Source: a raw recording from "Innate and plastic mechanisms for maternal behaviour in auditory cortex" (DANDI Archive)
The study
Virgin female mice can learn to retrieve isolated pups while co-housed with a mother and litter. The authors imaged calcium in excitatory or inhibitory neurons of auditory cortex while playing tones, recorded pup distress calls and calls morphed in tempo, to ask how much cortical sensitivity to calls is innate and how experience and oxytocin shape it.

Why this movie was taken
It is one of many recordings, including sessions planned at baseline, first retrieval and 24 h later. This C57BL/6 female was pup-naive, before co-housing. Prototypical calls (with the most common interval between syllables) were played; the session name appears to list calls 71b, p26 and j6a. Sound times are not stored. In vivo two-photon imaging of inhibitory neurons; a cell brightens as calcium rises with firing. The indicator is not named. One grey panel; scale not recorded; orientation may be rotated or mirrored. The clip covers 58.62 s (230 frames, about 0.26 s apart) from raw frames 155-388 of 1220. A 5-frame (1.3 s) running mean and slight smoothing blur fast changes; fine flicker is photon noise. Motion and bleaching are uncorrected; contrast is fixed. The excerpt was not chosen for its content and may be uneventful.

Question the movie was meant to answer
Do inhibitory neurons in a pup-naive female's auditory cortex change in brightness while prototypical calls are played, and if so which ones and when?

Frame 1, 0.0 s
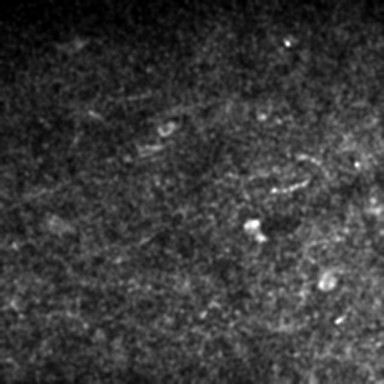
Inhibitory interneurons of the auditory cortex, sparse among unlabelled excitatory cells, carry the calcium indicator here. When an interneuron fires, voltage-gated channels admit calcium, and its soma and processes should brighten within a fraction of a second, then fade over a second or so as pumps clear the ion. Sound reaches these cells through thalamic and local excitatory input, and the GABA they release sets how strongly and precisely their neighbours respond. In other work, maternal experience and oxytocin shift this inhibition; this pup-naive female should show what sensitivity to prototypical calls exists beforehand.

At this moment only a few cells stand out. Two somata, one well above the other in the field, have bright rims around dimmer centres, as expected if the indicator is kept out of the nucleus. A beaded neurite, probably a dendrite or axon, runs above a compact bright pair beside a dark gap that may be a blood vessel. That pair could be an active cell, but also a strongly expressing, unhealthy or autofluorescent one. Faint neuropil fills the rest. A single frame cannot separate high resting fluorescence from firing, so this is a baseline, with no response to calls yet shown.

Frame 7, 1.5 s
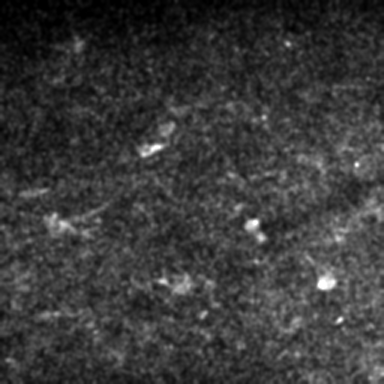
Several interneurons are probably starting to fire, in a staggered order. The elongated body beside the upper ring-shaped soma leads from about 1.0 s and is more than twice as bright by 1.5 s. The branched cell at the far side, with its thin process, and the lower central soma follow from about 1.3 s and roughly double. The round soma below the compact pair gains about a third. Shared auditory or arousal-related input could recruit scattered interneurons like this, and the running mean would stretch an abrupt calcium rise into about a second.

A depth shift would more likely bring cells up at one moment, and these do not rise together. Something smaller changed just before, however: the beaded neurite loses most of its signal and one bright punctum dims by roughly 40% around 0.8 s. In other work, axial movement of a few microns strongly alters boutons under 1 µm but changes somata about 10 µm across relatively little (PMC7318612). A slight shift may therefore have hidden the neurite, unless its own calcium fell. The compact pair does not brighten and the possible vessel gap stays dark.

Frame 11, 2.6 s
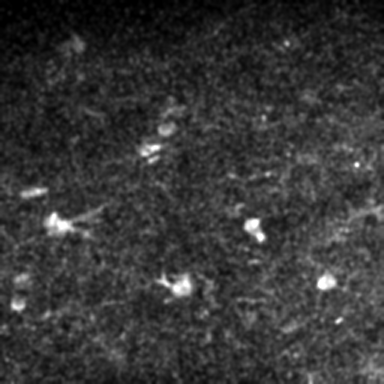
Calcium is probably still rising in a scattered group of interneurons, each on its own schedule. The branched cell and the lower central soma reach about four and five times their starting brightness by 2.6 s, each with its proximal dendrites. Two rounded bodies and a short strip near the far-side margin rise about fourfold, starting only around 1.5-1.8 s. The elongated body peaks near 2.0 s and the round soma near 2.3 s, about 60% above its start, and both are already falling while the branched cell climbs.

This spread of peaks fits separate firing better than one change of focus, which should also remove some structures as it adds others; no comparable cell body disappears here. Interneurons in other recordings from this mouse swing two- to fivefold over seconds while staying in place, so changes this large are within their range. The compact pair also gains nearly half, so it may be active after all.

A small depth change cannot be excluded, since a parallel strip appears beneath the elongated body. Without sound times, the event could follow a call, movement or arousal.

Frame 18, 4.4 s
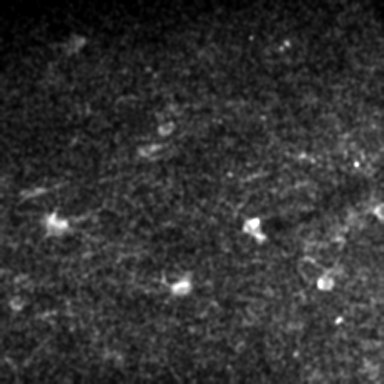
The interneurons that brightened together are now dimming at different rates, as expected if calcium is being cleared after unequal amounts of firing. The elongated body and the round soma are nearly back to their starting levels by 4.4 s. The rounded bodies and the strip near the far margin have lost about half their signal. The branched cell and the lower central soma still hold more than four-fifths, with the branched cell almost level from 3.6 s.

The branched cell's long process loses about half of its signal by 3.6 s, before its soma does. Thin dendrites clear calcium faster because they have more membrane for their volume, which probably explains this, although a slight loss of focus would also affect them first.

As these cells fade, the cell at the opposite margin doubles in brightness by 4.1 s, and the curved neurite above the compact pair starts to return. A separate interneuron firing later would look like this. The rises and staggered decays together make a good case for activity, but nothing links it to a call.

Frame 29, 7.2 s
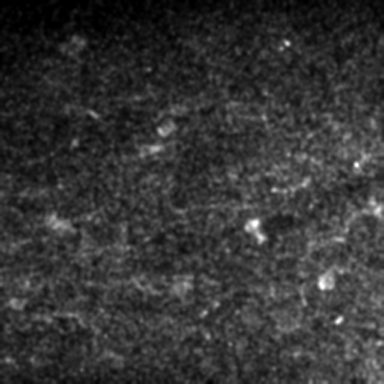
The branched cell and the lower central soma are probably clearing the last of their calcium. Both lose about half of their remaining signal by 6 s and then level off somewhat above where they began. Each had taken about 2.3 s to fall halfway from its peak, slower than the elongated body, so firing in these two cells probably lasted longer. Their shapes become hard to read because they approach the photon noise, so the diffuse patch left by the lower soma need not mean that it moved out of focus.

The compact pair dims by about a third, reversing its earlier gain; this rise and fall over several seconds leaves it as a possible active cell. The margin cell falls by 5.4 s and then brightens again by 6.9 s, on a different schedule from the branched cell. From about 6.7 s the beaded neurite above the pair begins to reappear at its original place. That could be calcium entering an axon or dendrite, or a small depth change that thin processes reveal before somata do. No sound time is available to tie any of this to a call.

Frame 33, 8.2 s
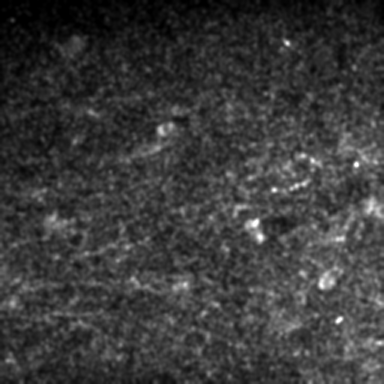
Activity now seems to pass from the somata to fine neurites, though a small depth change could also reveal these. The beaded neurite above the compact pair brightens along its whole visible length by 7.7 s and regains its starting intensity, while its curved neighbour more than doubles by 8.4 s. The swellings stay at the same places and brighten together. This suits spikes carrying calcium along an axon or a varicose dendrite, but a level process entering focus would do the same. In other work such thin structures change greatly when the plane moves a few microns (PMC7318612), so neurites alone cannot separate the two.

Most somata are quiet. The branched cell and the lower central soma keep fading slowly, and the elongated body stays low. The rims and dim centres of the round and upper somata fluctuate no more than photon noise, so they do not show the plane crossing nuclei. The compact pair holds nearly steady and the margin cell stays raised. No interneuron soma begins a clear rise that could be considered as a call response.

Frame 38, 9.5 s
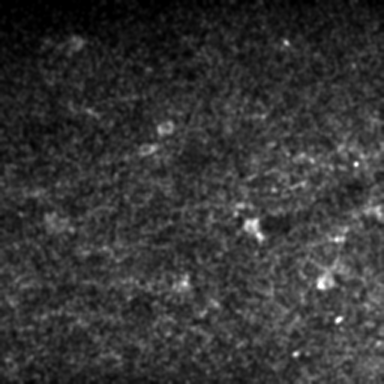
The brief signal in the beaded neurite is ending, while processes above the round soma remain bright. The beaded neurite loses about 40% by 9.2 s and its curved neighbour nearly half, both staying in place. Calcium clearance over about a second would do this, as would a small depth change, to which thin processes are most sensitive. A bright point where processes meet above the round soma holds its signal instead, so the neurites do not all behave alike. The margin cell also stays raised.

The round soma changes little in total, and the brighter patch in its lower part is no larger than photon noise produces; its firing cannot be inferred from that. The elongated body beneath the upper soma, the branched cell and the lower central soma stay low, so the somatic event that began near 1 s has not repeated. The compact pair keeps its place, and its apparent angular outline is too small a change to show a new plane. No soma offers a clear candidate for a call response here.

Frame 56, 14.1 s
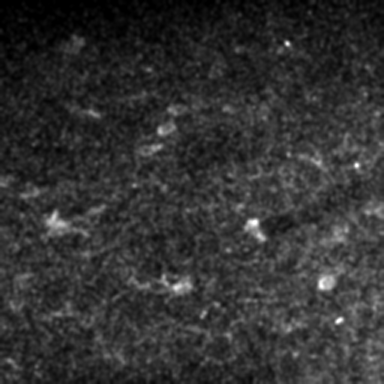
The branched cell and the lower central soma probably fire again, after a brief burst of neurite signals and a small brain movement. Near 10.2 s a thick process above the round soma, probably its dendrite, brightens with its branch point, the curved neurite, the beaded neurite and a short process beside the compact pair. The round soma itself gains little. Shared input to these processes or a slight depth change could explain them.

The tissue then moves sideways at about 12.3 s by less than a tenth of a soma's width, and even the compact pair dims as averaging spans the motion. From 12.5 to 14.1 s the branched cell doubles and the lower central soma more than doubles, with the branched cell's process and the elongated body also rising. The round soma and upper soma hardly change, so refocusing of the whole field is unlikely. The same two cells dominated the first event, suggesting shared input. Movement and arousal alter interneuron activity in auditory cortex in other work (PMC10216262), and movement comes first here, so it competes with a call as the cause. Sound times would be needed to choose.

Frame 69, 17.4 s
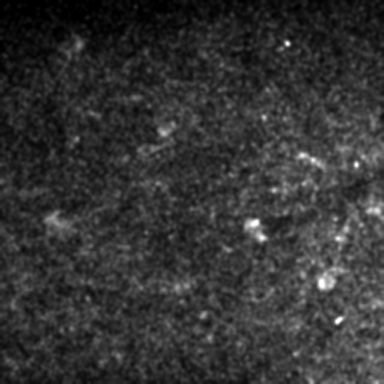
The second rise in the branched cell and the lower central soma ends quickly, probably as calcium is cleared after brief firing. Both lose most of their gain by 15.4 s and then stay low to 17.4 s. This fall takes under a second to reach halfway, against more than two seconds after the first event, as expected if fewer spikes were fired. The other somata do not dim with them, so a general loss of focus is not needed.

The curved neurite above the compact pair behaves differently along its length: its far stretch is bright until about 15.4 s, the whole process dims near 16 s, and its nearer beads brighten by 17.4 s. Local calcium entry in separate parts of one or two neurites could do this; a tilted process crossing the plane remains possible, because such thin structures are sensitive to small depth changes. The oblique beaded process near the round soma also returns by 17.4 s. The round soma is only slightly brighter overall and its lopsided rim is within photon noise, so it gives no clear evidence of firing.

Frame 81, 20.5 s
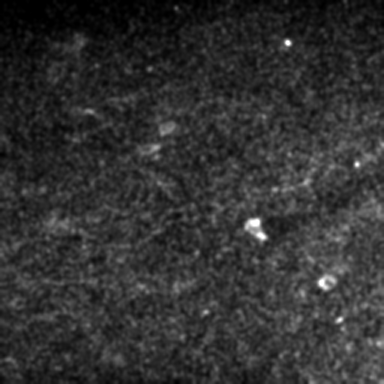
A short-lived signal passes through the curved neurite and the processes above the round soma, while most cell bodies stay quiet. The curved neurite peaks near 17.9 s, at about four times its final level, with its beads bright together and at fixed places. At the same moment the process joining the round soma to the oblique beads, perhaps its dendrite, and their meeting point brighten. All fade over the next second or so, a pace that fits calcium clearance. A small depth change could also reveal such fine processes briefly, so firing is likely but not proven.

The round soma does not clearly rise or fall with them, and its ring at 20.5 s is within photon noise. The straighter beaded neurite brightens around 20 s, out of step with the curved one. The compact pair gains gradually, its lower member by about a third, without changing place, making it another possible active cell. The branched cell and the lower central soma stay near their lowest levels. No somatic response that could be matched to a call is evident.

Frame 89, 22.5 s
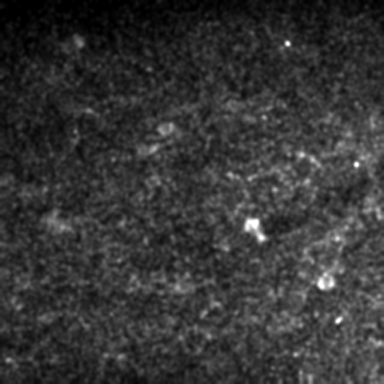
The brain moves sideways and returns, and several fine neurites brighten afterwards without the branched and lower central cells joining them. The shift peaks near 21.0 s at less than a tenth of a soma's width and is over by 22.3 s; blurring across it probably explains the lost detail in the straighter beaded neurite. By 22.3-22.5 s the curved neurite, a beaded network beyond the compact pair and the processes above the round soma are all brighter. Shared activity in these neurites would do this, but so would a slight difference in depth after the movement.

The branched cell and the lower central soma stay near their resting level, unlike after the movement at 12.3 s, so movement does not reliably drive or mimic their signal. The round soma's total barely changes, and the filling and reopening of its centre are within photon noise. The compact pair is now about a fifth brighter in its upper member than at 20 s, again without moving, and may contain raised calcium. No call-related rise can be identified.

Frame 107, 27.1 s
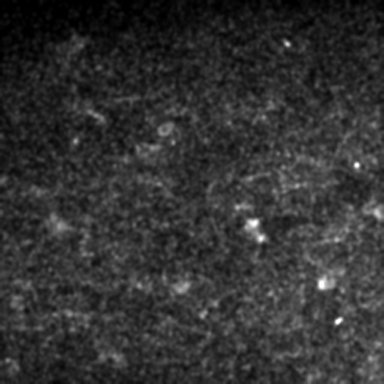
Most interneuron somata are quiet here, and the clearest event is a brief rise in the cell at the margin beyond the possible vessel. It gains from about 25.6 s and nearly doubles by 26.9 s. Calcium from a short burst could do this in one cell while its neighbours stay low; because the cell lies at the edge of the field, a small movement into view also remains possible. A short process above the compact pair flares at almost the same time and is already weakening by 27.1 s, perhaps a neurite with the same input.

Before this, the processes above the round soma and the network beyond the compact pair faded by about 24 s, and the pair returned from its raised level to its usual one. The round soma's total is steady, and its one-sided look is no larger than photon noise, so it shows neither firing nor an oblique cut past the nucleus. The lower central soma gains only slightly and the branched cell stays at baseline. Nothing here can be matched to a call.

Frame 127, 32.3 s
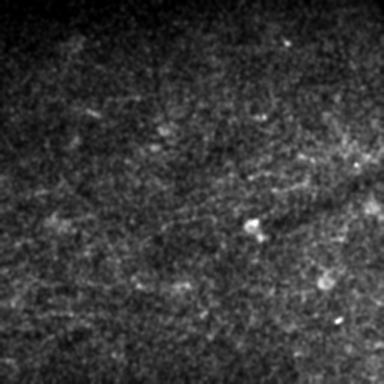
Individual interneurons show small, separate rises here, and the round soma gives its clearest one since the start. It brightens by about 40% across its body, peaking near 28.2 s, and is back near its usual level by 29.2 s. A brief burst of spikes would produce this, and its outline gives no reason to prefer refocusing, since its one-sidedness before and after is within photon noise. The event is modest, so it remains a candidate only.

The branched cell and the lower central soma then rise together to roughly one and a half times their recent level by 29.4-29.9 s and fade by 31 s. These two also rose together in both earlier events, which suggests shared drive. The margin cell loses its signal after 27 s and recovers only partly.

By 31.5-32.3 s the straighter beaded neurite brightens along its length, with beads at the same places as before. This could be activity in the neurite or a small depth change that leaves somata little affected. Without sound times none of these rises can be assigned to a call.

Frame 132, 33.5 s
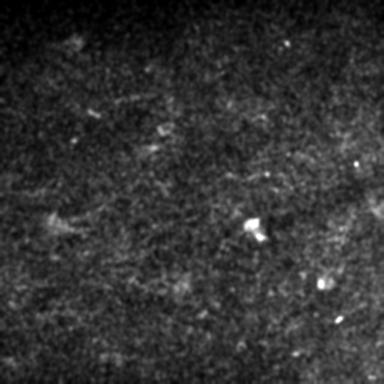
The compact pair brightens, which makes it the main candidate for activity in this interval. Its upper member gains about 30% and its lower member nearly half between 32.3 and 33.5 s, while both keep their place and outline. Raised calcium would do this, and partial saturation means that the true gain may be larger. The pair made similar excursions near 2.6 and 22 s, so it is not simply an inert or autofluorescent object.

At the same time a second row of beads beyond the pair brightens to its highest level so far, near 33.0-33.3 s, as the straighter beaded neurite next to it loses about a third. The beads stay at fixed places. Separate neurites could be active in turn, although a slight depth change could also favour one over the other.

The branched cell rises modestly and shows a short process; the lower central soma does not follow. The round soma is steady in total, and the bright spot on one side of it is within photon noise. No rise can be matched to a call.

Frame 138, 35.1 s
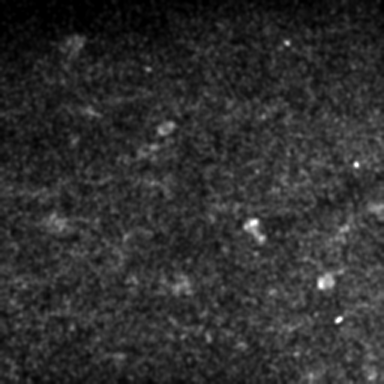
The compact pair falls back, completing a rise and fall over about two to three seconds that fits a calcium transient. Both members lose about 30% between 33.8 and 35.3 s. The narrow bridge that seems to link them varies no more than photon noise, so it does not weaken this reading.

The fine neurites beyond the pair fade with it. The second row of beads is almost gone by 35.1 s, and the straighter beaded neurite and the curved one drop to about half. Their joint loss could mean that shared activity has ended, or that the tissue has shifted slightly in depth, which would hide thin processes while sparing somata. The branched cell also gives up its modest gain, and its process fades.

The round soma and the upper soma do not change in total, and their changing outlines stay within noise; a large movement in depth would be expected to alter them. The lower central soma stays low. The pair's transient is a plausible response to something, but nothing identifies that as a call.

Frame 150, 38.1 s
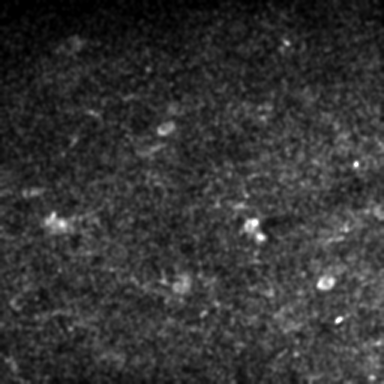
The branched interneuron probably starts firing again, ahead of the cells that joined it before. It roughly doubles between 36.1 and 36.9 s, shows short processes and holds that level to 38.1 s. An abrupt rise blurred by the running mean, followed by a plateau, suits sustained spiking. The lower central soma gains only slightly, and the elongated body stays low. A return of the whole field to an earlier plane should lift them together, as it did not.

A small sideways movement, well under a tenth of a soma's width, comes just before the rise at 36.1 s. The rise from 12.5 s also followed movement, though the larger shift at 21.0 s was followed by none, so movement or arousal may contribute without being sufficient. A call played near then is equally possible.

The round soma's total is unchanged, and its passage from a one-sided body to a ring is within photon noise, so it cannot mark a recurring depth. Fine neurites beyond the compact pair stay faint, and the pair's lower member fluctuates around its usual level. The branched cell is the clearest candidate here, with its trigger unknown.

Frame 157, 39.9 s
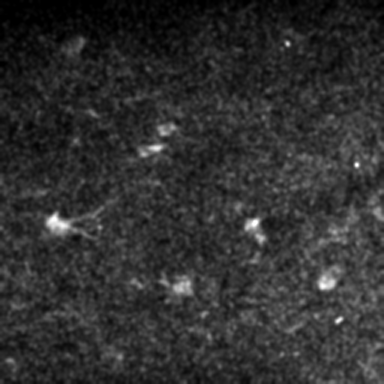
The branched interneuron's calcium probably climbs further as the elongated body joins in. The branched cell gains another third or more by 39.9 s, more than two and a half times its level before the rise, and two long dendrites become visible, as expected if spikes are filling soma and dendrites together. The elongated body, flat until 38.4 s, more than doubles by 39.9 s. The lower central soma rises more gradually. These three also dominated the first event, and the short strip near the far margin brightens briefly again at 38.4 s, so a partly shared group of interneurons seems to be recruited for a second time.

The order differs: the elongated body led the first event and comes late here, and the rounded bodies near the far margin do not return. Recrossing the same plane should have restored the same set, so separate firing fits better, although a small depth change cannot be excluded. The round soma rises only slightly, the upper soma stays within noise, and the compact pair shows no clear change. Whether a call, movement or arousal drove the group is unknown.

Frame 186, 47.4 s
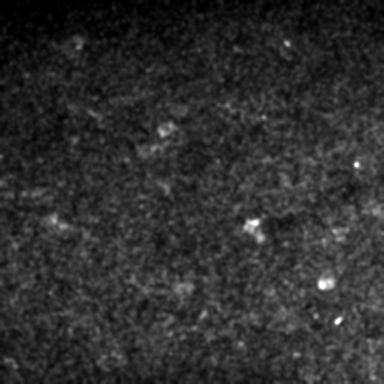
The lower central soma probably keeps firing after its partners stop, the strongest cell-specific signal so far. The elongated body is back near baseline by 41.5 s, and the branched cell falls by more than 40% by 43.0 s and loses its dendrites. Meanwhile the lower central soma rises by nearly half to 41.5 s, stays bright with its short process and peaks at 43.3 s. Continued spiking would sustain its calcium for these seconds. When the first event ended, these two cells declined at nearly the same rate, so one plane does not fix their relation. A small depth change could still add to the difference.

The lower central soma then falls by half within about two seconds and reaches its resting level by 47.4 s, as calcium clearance would predict. The branched cell recovers slightly near 44.5 s before fading too, and the margin cell shows a separate rise near 44 s. The round soma stays steady in total, and its two bright parts are within photon noise. Without sound times, even this good candidate for activity cannot be called a response to pup calls.

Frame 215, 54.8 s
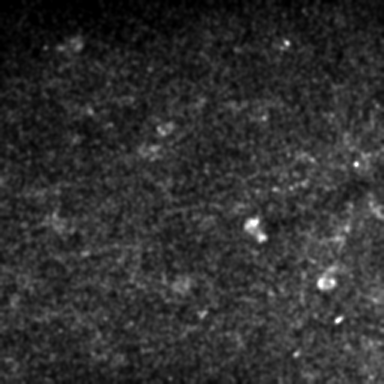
The interneurons that were strongly active are mostly quiet, and only small, scattered signals remain. The lower central soma stays near its resting level, and the branched cell rises modestly around 52-53 s. The second row of beads beyond the compact pair brightens briefly near 51.5-52.2 s, and the straighter beaded neurite returns by 54.5 s, reaching about half of its brightness near 8.2 s. Different neurites again peak at different times, which suits separate activity, but slight depth changes could contribute because these processes are thin.

The round soma gains about a quarter by 54.5 s, together with a thick process above it that is probably a dendrite. Calcium entering both would look like this. The soma's rise is small relative to its ordinary fluctuations, and the apparent change from a one-sided body to a ring is within photon noise, so it is a weak candidate and no proof of a return to an earlier depth. The compact pair's lower member rises and falls twice without moving. No event here can be tied to a call.

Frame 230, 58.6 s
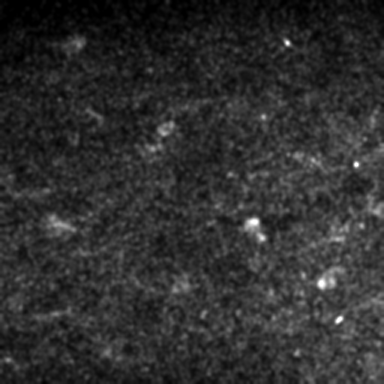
The clip ends with weak, mostly neurite-scale signals and no renewed large rise in the interneuron somata. The beaded neurite falls to its lowest level by 56.1 s, and the process above the round soma fades with it, then partly returns by 57.6-58.4 s without the beaded one. The curved neurite doubles by 58.4 s. Separate activity in fine processes would explain these differences, although small depth changes could alter such thin structures too. The branched cell gains about half after 56.8 s, while the round soma's total hardly changes and its two lobes stay within photon noise.

Over this clip, a subset of interneurons changed far more than noise: the branched cell and the lower central soma rose together three times, with the elongated body taking part and the small bodies near the far margin joining once. The round soma, upper soma and puncta stayed in place meanwhile, so most of these large rises probably report calcium. Whether they were responses to the calls cannot be decided, because no sound times are available and movement preceded two of the rises.

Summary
Inhibitory interneurons receive sound-driven input from thalamus and neighbouring excitatory cells, and release GABA that shapes when and how strongly those neighbours fire. Spikes admit calcium, so an active interneuron should brighten quickly, then fade as calcium is cleared.

Here a subset of interneurons brightened repeatedly. In the first event, from about 1.0 s, the elongated body led and the branched cell, lower central soma and small bodies near the far margin followed, reaching three to five times their starting level by 2.0-2.8 s. They then fell at different rates, reaching halfway in about 1 to 2.3 s. The branched cell and lower central soma doubled again, briefly, at 12.5-14.1 s. In the third event the branched cell rose from 36.1 s and peaked at 39.9 s, while the lower central soma peaked at 43.3 s and faded by 47 s. The round and upper somata kept their places, and their ring-like or one-sided looks varied no more than photon noise. Several thin neurites flickered for a second or two at fixed places. The large somatic rises are therefore probably calcium. Small depth changes may add to them and matter most for the neurites: in other work, shifts of a few microns strongly alter boutons but change somata relatively little (PMC7318612).

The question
Some interneurons do change in brightness: the branched cell and lower central soma (1.3-6, 12.5-15 and 36-47 s), the elongated body (1.0-4 and 39-41 s), and more briefly the round soma (peaks near 2.3 and 28.2 s), the compact pair (near 2.6 and 33.5 s) and the margin cell (near 4, 27 and 44 s). Their abrupt onsets, cell-by-cell timing and slow decays fit firing. The best single case is the lower central soma at 41-44 s, which stayed bright as its partners dimmed. The movie does not show that calls caused any of these rises. Sound times are missing, and small sideways brain movements came just before the rises at 12.5 and 36.1 s, although the one at 21.0 s was followed by no such rise. Innate call sensitivity is neither shown nor excluded, and the clip offers no comparison with experience or oxytocin.

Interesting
1. The same interneurons are recruited together more than once. The branched cell and lower central soma rise in all three events and the elongated body joins them, but in a different order each time. They may share auditory, arousal or local input. Confidence: high for co-occurrence, moderate that it is calcium, low for the cause. Test: align to recorded sound times, with pupil and locomotion tracking.

2. Neurites above the compact pair and beside the round soma flare separately, near 8.2, 10.2, 17.9 and 33 s, with beads brightening together at fixed places. This could be spikes in individual axons or dendrites, or slight refocusing. Confidence: moderate for separate timing, low for cause. Test: a calcium-insensitive red fill and fast volumetric imaging.

3. Three compact puncta stay in place throughout. Two vary no more than photon noise, partly because they saturate, but one loses roughly 40% of its brightness near 0.8 s as the beaded neurite fades. If they are autofluorescent deposits, that dimming is the best hint of a small depth shift just before the first event. Confidence: moderate for the dimming, low for identity. Test: spectral imaging and a z-stack.

